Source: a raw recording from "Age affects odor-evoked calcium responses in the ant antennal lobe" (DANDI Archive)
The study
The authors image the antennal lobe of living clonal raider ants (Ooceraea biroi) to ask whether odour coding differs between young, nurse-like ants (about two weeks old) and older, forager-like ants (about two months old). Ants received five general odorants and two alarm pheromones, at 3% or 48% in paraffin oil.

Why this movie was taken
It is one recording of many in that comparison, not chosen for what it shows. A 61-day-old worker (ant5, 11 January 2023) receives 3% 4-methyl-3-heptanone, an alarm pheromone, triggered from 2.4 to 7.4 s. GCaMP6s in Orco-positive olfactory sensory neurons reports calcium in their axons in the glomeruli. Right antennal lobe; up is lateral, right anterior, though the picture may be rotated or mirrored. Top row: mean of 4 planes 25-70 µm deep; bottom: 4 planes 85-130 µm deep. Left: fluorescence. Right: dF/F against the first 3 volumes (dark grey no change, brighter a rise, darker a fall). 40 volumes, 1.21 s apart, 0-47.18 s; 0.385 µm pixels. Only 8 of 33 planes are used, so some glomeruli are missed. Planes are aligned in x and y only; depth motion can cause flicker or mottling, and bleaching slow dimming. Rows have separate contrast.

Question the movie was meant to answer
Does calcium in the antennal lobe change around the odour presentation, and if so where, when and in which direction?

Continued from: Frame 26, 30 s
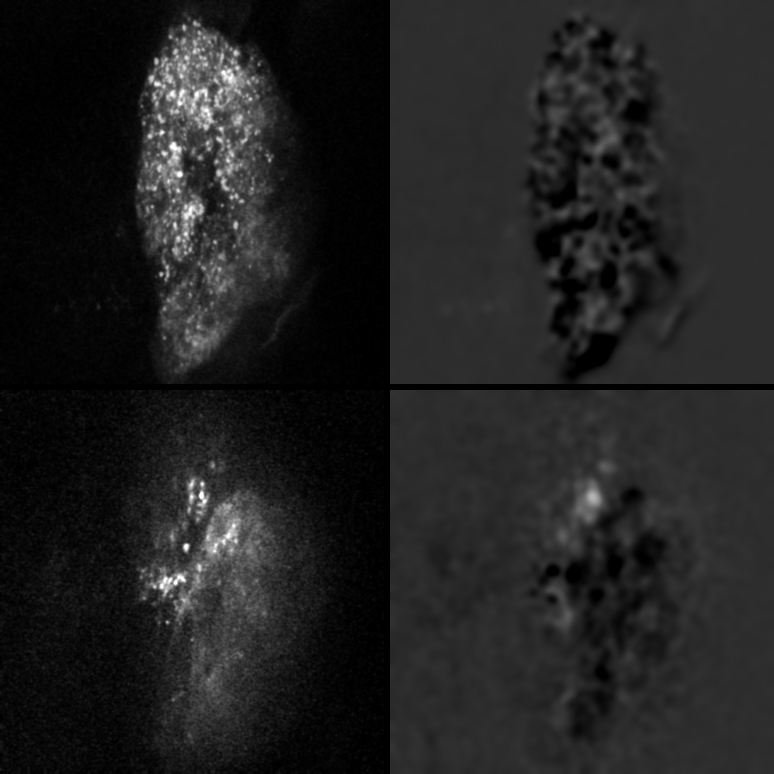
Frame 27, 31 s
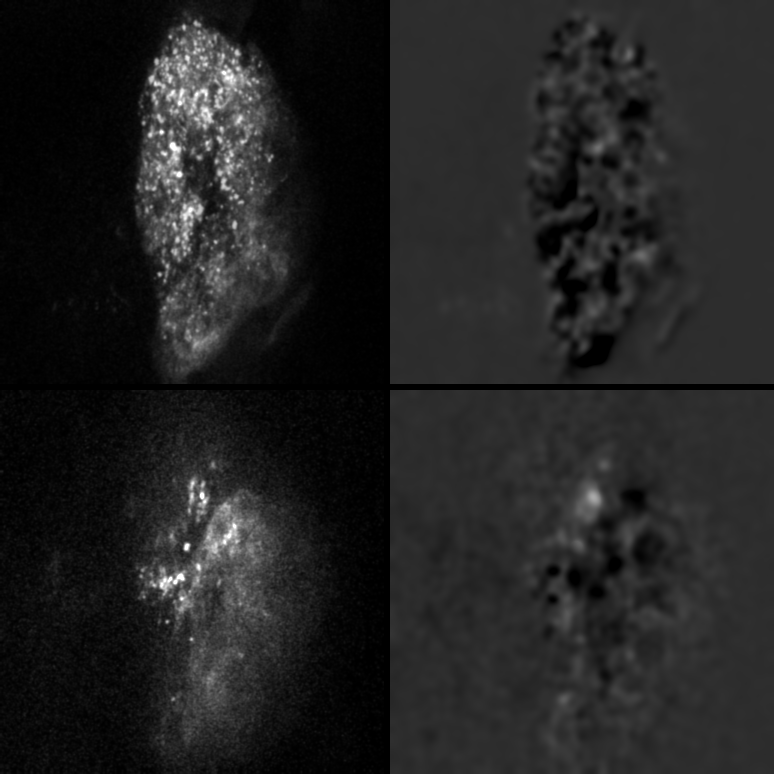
The oval compartment beside the deep neuropil stays lit for a second volume, about 24 s after the odour trigger ended, while much of the surrounding neuropil partly returns toward baseline. The deep neuropil lightens, its lower strip goes from dark to about baseline, and the fibre outside the shallow lobe shows weaker paired edges. The oval barely dims, so one shift of the whole tissue, which I favoured at 30 s, does not explain everything.

The neighbouring puncta and the patch below them also keep their brightness, although the curved patch loosens. A depth offset confined to this corner of the tissue would hold the oval and its neighbours up together. Calcium from spontaneous firing, reported by slowly decaying GCaMP6s, could also outlast a brief movement, but would not explain the puncta as simply. Neither reading ties the oval to the pheromone.

The neuropil's rapid lightening again argues against bleaching or steady inhibition of the terminals as the whole cause of its darkening. One rounded patch stays dark inside a paler rim, as at 4 s, which fits a displaced glomerular outline. No shallow glomerulus rises as a unit.

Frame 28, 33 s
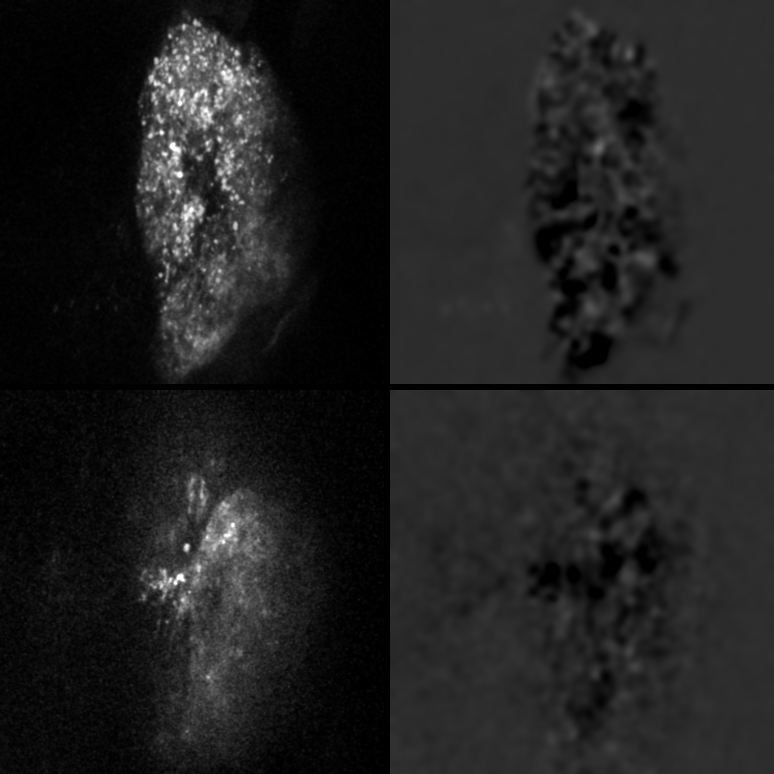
The oval compartment beside the deep neuropil loses its whole signal within one volume, about 25 s after the odour trigger ended, falling from about 30% above to 8% below baseline, and dark spots now mark its place. GCaMP6s should still glow after 1.2 s if axon terminals had simply stopped firing, so slow calcium clearance, which I left open at 31 s, now looks unlikely; a local depth offset that has just reversed or changed fits better.

The surrounding tissue changes in the same step. The oval's strands dim and form a narrower outline in the fluorescence, dark spots among the neighbouring puncta enlarge and merge, and the deep neuropil's rounded patch and paler rim give way to new dark blocks beside paler ones. A bright point also appears lower in the neuropil, as if another structure had come into focus. Inhibition of the terminals would not readily explain that reshuffling. Shallow glomeruli keep their mottling, with none rising as a unit.

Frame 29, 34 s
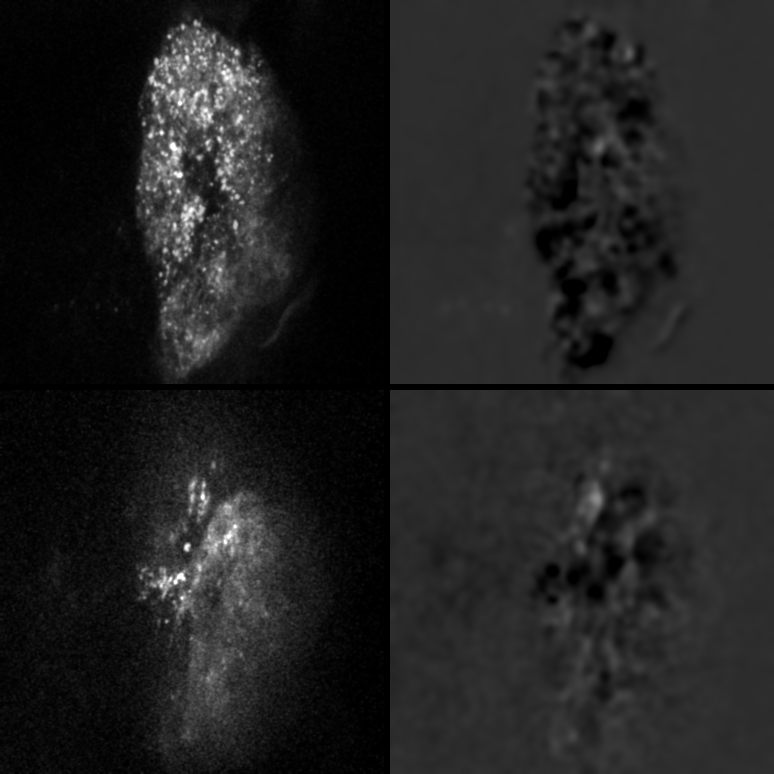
The oval compartment beside the deep neuropil lights up again within one volume, about 27 s after the odour trigger ended, though only about half as strongly as at 30-31 s, so its appearance is again unrelated to pheromone delivery. GCaMP6s can rise this fast if axons sharing a receptor fire a burst, but the one-volume loss at 33 s followed by this return fits tissue moving out of the imaged depth and back better.

Other structures change in the same step. The oval's strands widen and break into crisp puncta in the fluorescence, the fibre outside the shallow lobe sharpens, the merged dark patch among the neighbouring puncta separates into round spots, and the bright point lower in the neuropil disappears. The neuropil's lower strip now shows pale lengthwise streaks, perhaps axon bundles shifted into view. The oval again fills most on its side facing the neuropil, with faint flanking spots. No shallow glomerulus rises as a unit.

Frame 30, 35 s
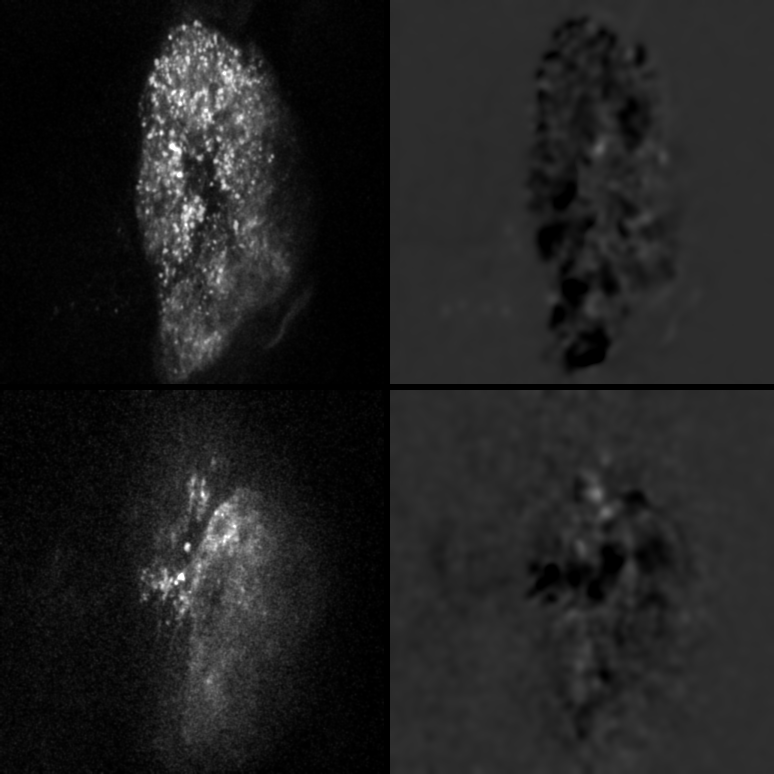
The oval compartment beside the deep neuropil loses its even filling within one volume, about 28 s after the odour trigger ended, leaving a bright spot in its upper part and another at its edge toward the neuropil. Calcium clearing from axons that share a receptor should dim the compartment more evenly and slowly, so this break-up supports the tissue movement I favoured at 34 s. Local firing in a few axon branches could also leave spots, but would not explain the wider change.

The dark spots among the neighbouring puncta merge again, as at 33 s, although the oval does not vanish this time. In the deep fluorescence, a ring-like outline sharpens near the neuropil's tip, perhaps the rim of a glomerulus coming into focus. The shallow glomeruli lighten along the flank nearest the outer fibre, whose paired edges fade, while the opposite margin and lower tip stay dark. Such uneven change suggests tilting or deformation, and no shallow glomerulus rises as a unit.

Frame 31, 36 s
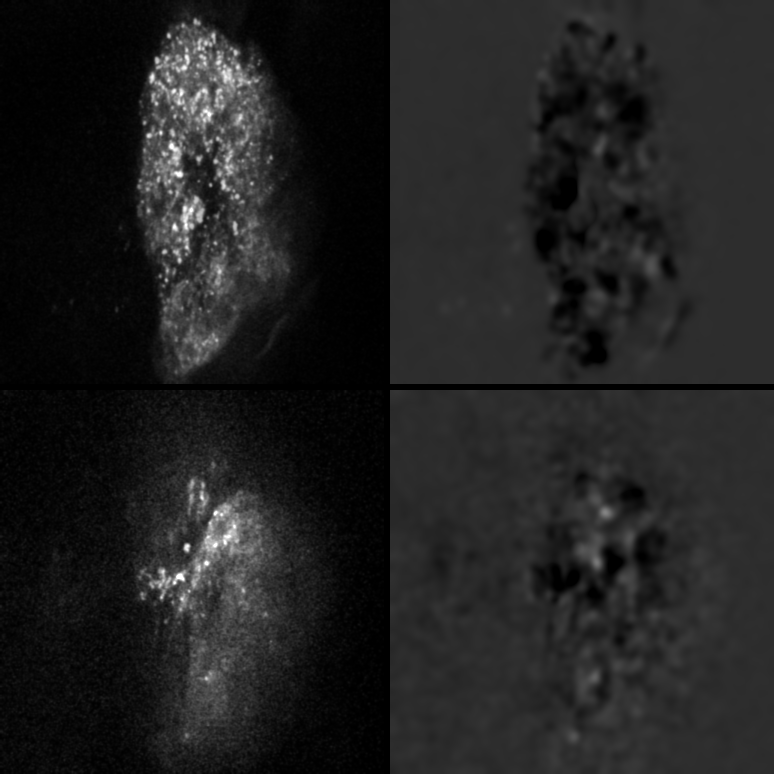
The lobe is most likely still moving through the imaged depth, about 29 s after the odour trigger ended, and the olfactory sensory axons show no coordinated calcium rise. The oval compartment loses the spot in its upper part and darkens along its outer side, but keeps the spot at its edge toward the deep neuropil. Its strands narrow to the slim outline seen at 33 s, and the bright point lower in the neuropil returns with it. That pairing suggests the tissue partly revisits an earlier position, which independent firing in separate axons would not readily explain.

A new bright patch beside the neighbouring puncta, with fine lengthwise streaks below them, is probably axon bundles moving into view. The shallow glomeruli become more coarsely mottled, with dark patches reaching farther up the lobe, and the outer fibre dims and regains its paired edges. The flank lightening at 35 s therefore did not last, and no shallow glomerulus rises as a unit.

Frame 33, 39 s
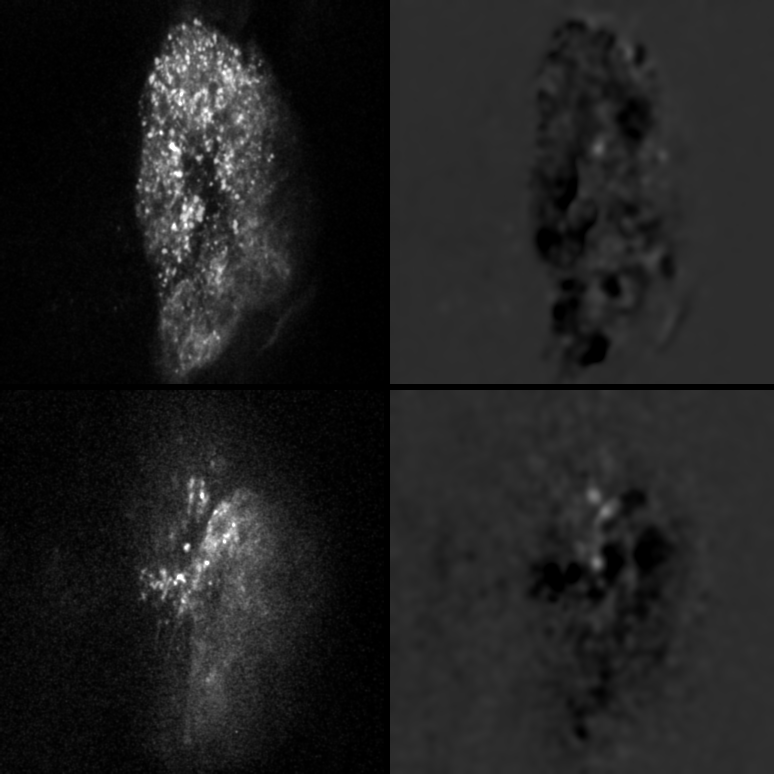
The olfactory sensory axons still give no sustained, glomerulus-wide calcium signal 30-31 s after the odour trigger ended. The oval compartment partly fills at 38 s, to only about 10% above baseline, then breaks into two small spots by 39 s as its strands separate into crisp puncta in the fluorescence. As at 35 s, this points to a change in which axon swellings are in focus, although firing in a few branches could leave similar spots.

One rounded patch in the deep neuropil, already well below baseline, darkens further. Falling calcium in one glomerulus's terminals, through less firing or presynaptic inhibition, could look like this. A depth shift is at least as likely, because the lower strip loses its bright point and turns dark in the same interval. The shallow glomeruli lose much of their coarse mottling, so bleaching cannot explain the changes at both depths, but their lower tip stays dark and none rises as a unit.

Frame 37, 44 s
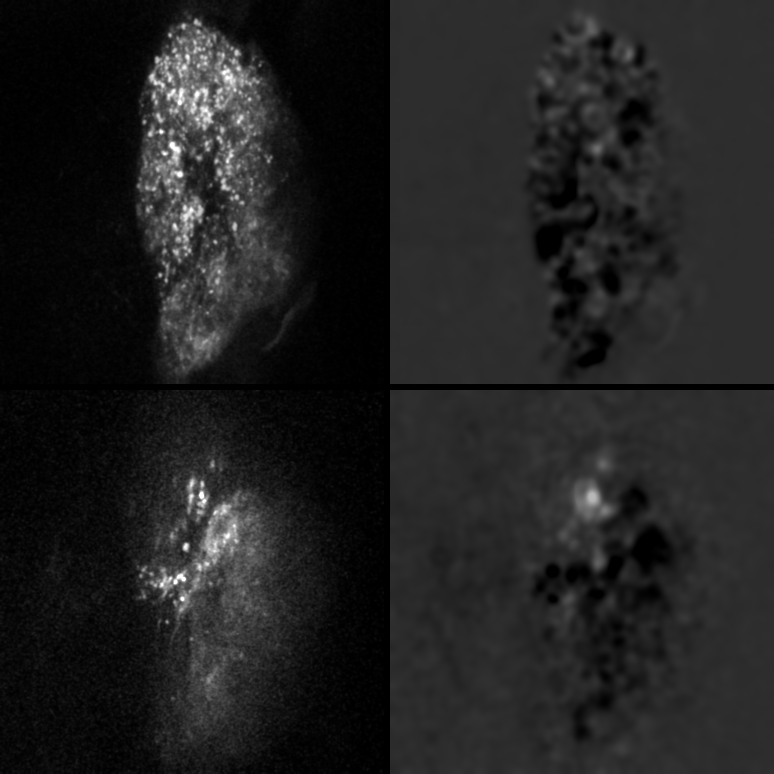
The oval compartment beside the deep neuropil fills again, 33-36 s after the odour trigger ended, so this rise is not time-locked to pheromone delivery. It brightens at 40 s, slips back at 41 s, then grows around one persistent spot until a rounded compartment with a bright core is lit at 44 s, at about 37% above baseline. Spontaneous firing in axons sharing a receptor could build calcium this way, and the climb is slower than the jump at 34 s. Movement still competes: the outer fibre gains a bright edge at 42 s and loses it by 44 s, the merged dark spots among the puncta separate, and the shallow glomeruli turn coarsely mottled.

The rounded deep patch stays about 25-30% below baseline throughout, even as other structures change. It has been sinking gradually since about the end of the odour and had lost some 20-25% by 22-25 s. So slow a fall, with flicker on top, fits a growing local depth offset or bleaching better than inhibition switched by the pheromone, though lower terminal calcium cannot be excluded. No shallow glomerulus rises as a unit.

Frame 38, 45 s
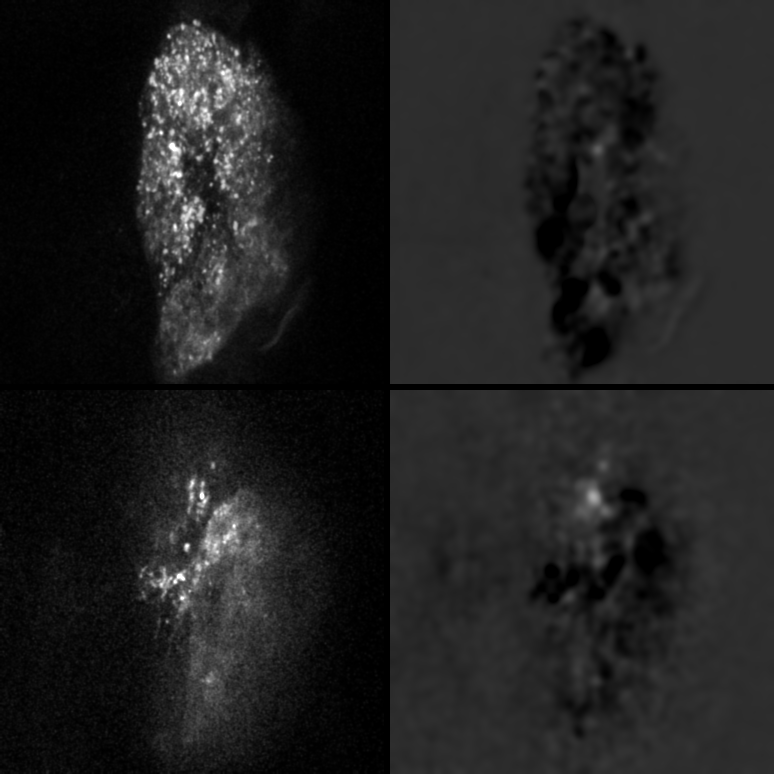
The oval compartment beside the deep neuropil starts to lose its signal about 37 s after the odour trigger ended: its rounded outline dissolves into a diffuse glow, while a dimmer core remains. This partial fall could suit GCaMP6s decaying after a spontaneous burst better than the abrupt loss at 33 s did. But the neighbouring puncta and the patch below them fall in the same step, as movement would predict.

Movement is clearly present elsewhere too. The shallow glomeruli lose most of their pale patches, and dark spots along one flank merge into larger rounded blocks. Fewer spikes or presynaptic inhibition could lower calcium in those axon terminals, but the deep neuropil's lower strip lightens and regains a faint bright point, and the outer fibre's paired edges return. A shift or tilt in depth explains these opposite changes better.

The rounded deep patch stays dark, though its outline changes. No shallow glomerulus rises as a unit.

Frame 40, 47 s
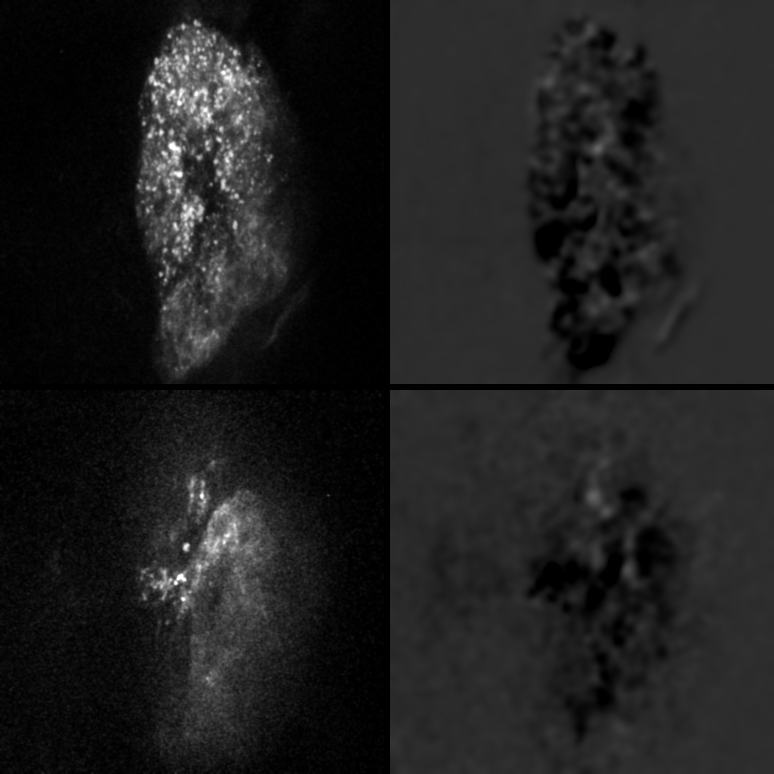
The oval compartment beside the deep neuropil dims out about 38-40 s after the odour trigger ended. Its core and diffuse glow persist almost unchanged at 46 s, then only two faint spots remain at 47 s. The partial loss at 45 s could have been calcium clearing after a spontaneous burst, but the rest disappears within one volume, faster than GCaMP6s should decay. At 47 s its strands also narrow, as at 33 and 36 s, while the lower strip loses its bright point and darkens, the dark spots among the puncta merge, and the outer fibre's paired edges strengthen. Movement is therefore the likelier cause.

The rounded deep patch, long below baseline, pales slightly and gains a bright inner edge, which favours displacement over lasting inhibition of its terminals.

The recording ends without a clear pheromone response in the sampled axons. The oval's 5 s rise had plausible timing, but equally strong rises recur without odour, each shared with its neighbours. A weak response, or one in unsampled glomeruli, could be missed.

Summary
Olfactory sensory neurons carry odour signals from the antenna to the antennal lobe, where axons sharing a receptor generally converge on one glomerulus. Spikes admit calcium into their terminals, driving transmitter release, and GCaMP6s reports this input.

At 0-1 s the lobe was at rest, apart from a 7% dimming of the whole shallow lobe. Around 2 s, a small oval compartment beside the deep neuropil, perhaps a glomerulus or a pair of axon bundles, rose above baseline. It filled most evenly at 5 s, about 50% above baseline and 2.4 s after the trigger, and had shrunk to a diffuse glow by 7 s. It brightened repeatedly without odour delivery, notably at 11, 13-17, 19, 25, 30-31, 34, 40 and 44-46 s, and was as bright at 17 s as at 5 s. Its rises and falls were shared with two flanking spots and the neighbouring puncta, and some took a single volume, so movement through the imaged depth explains most of them. Dark patches deepened gradually in the deep neuropil and puncta from about 7 s, and the shallow lower tip was dark from 2 s. One small shallow patch beside the unlabelled gap stayed weakly bright from 4 s to the end. No shallow glomerulus visibly rose as a unit.

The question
Fluorescence changes around the odour, but this movie shows no convincing calcium response. The only candidate, the oval, has plausible timing. But it began rising near the trigger, faded before the odour ended, equalled its 5 s brightness at 17 s, and at 5 s rose no more than its flanking spots would predict from their later, odour-free flicker. Other recordings of the same study show what a response looks like. In this same ant, 3-hexanone raised one deep glomerulus to about 90% above baseline, then let it decay smoothly for some 25 s. In two other ants of this age, the same pheromone probably recruited one compact shallow glomerulus, by up to about 60%, lasting tens of seconds. Nothing here behaves that way, and a second recording of this ant with the same pheromone shows no comparable rise in the oval, though its planes lie at slightly different depths. The falls spread alongside displaced outlines, so they do not establish inhibition. A single trial cannot show an age effect, and a weak response or one in unsampled glomeruli may have been missed.

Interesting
1. The oval brightens repeatedly, brightest on its side facing the neuropil, and its flanking spots follow it closely. Its axons might fire in spontaneous bursts, but my confidence is low, because the nearby puncta change in the same steps and its strands change focus. Odour-free and solvent trials, a calcium-insensitive second fluorophore and full-volume three-dimensional alignment would test this.

2. Several deep patches darken gradually from about the odour's end, one of them to about 40% below baseline, while the whole shallow lobe loses only about 12%. Bleaching shared by the lobe is too small to explain that; lasting displacement is likelier than reduced firing or presynaptic inhibition, and confidence in inhibition is low. The same reference fluorophore, followed by GABA-receptor blockers if the fall survives correction, could separate these.

3. Sensory terminals are strikingly punctate at rest, most clearly in the shallow lobe. The puncta may be axonal swellings rich in synapses or mitochondria, or aggregated indicator. I am confident of the pattern but not its cause. Staining for GCaMP, a presynaptic protein and mitochondria, compared across ages, would identify them.

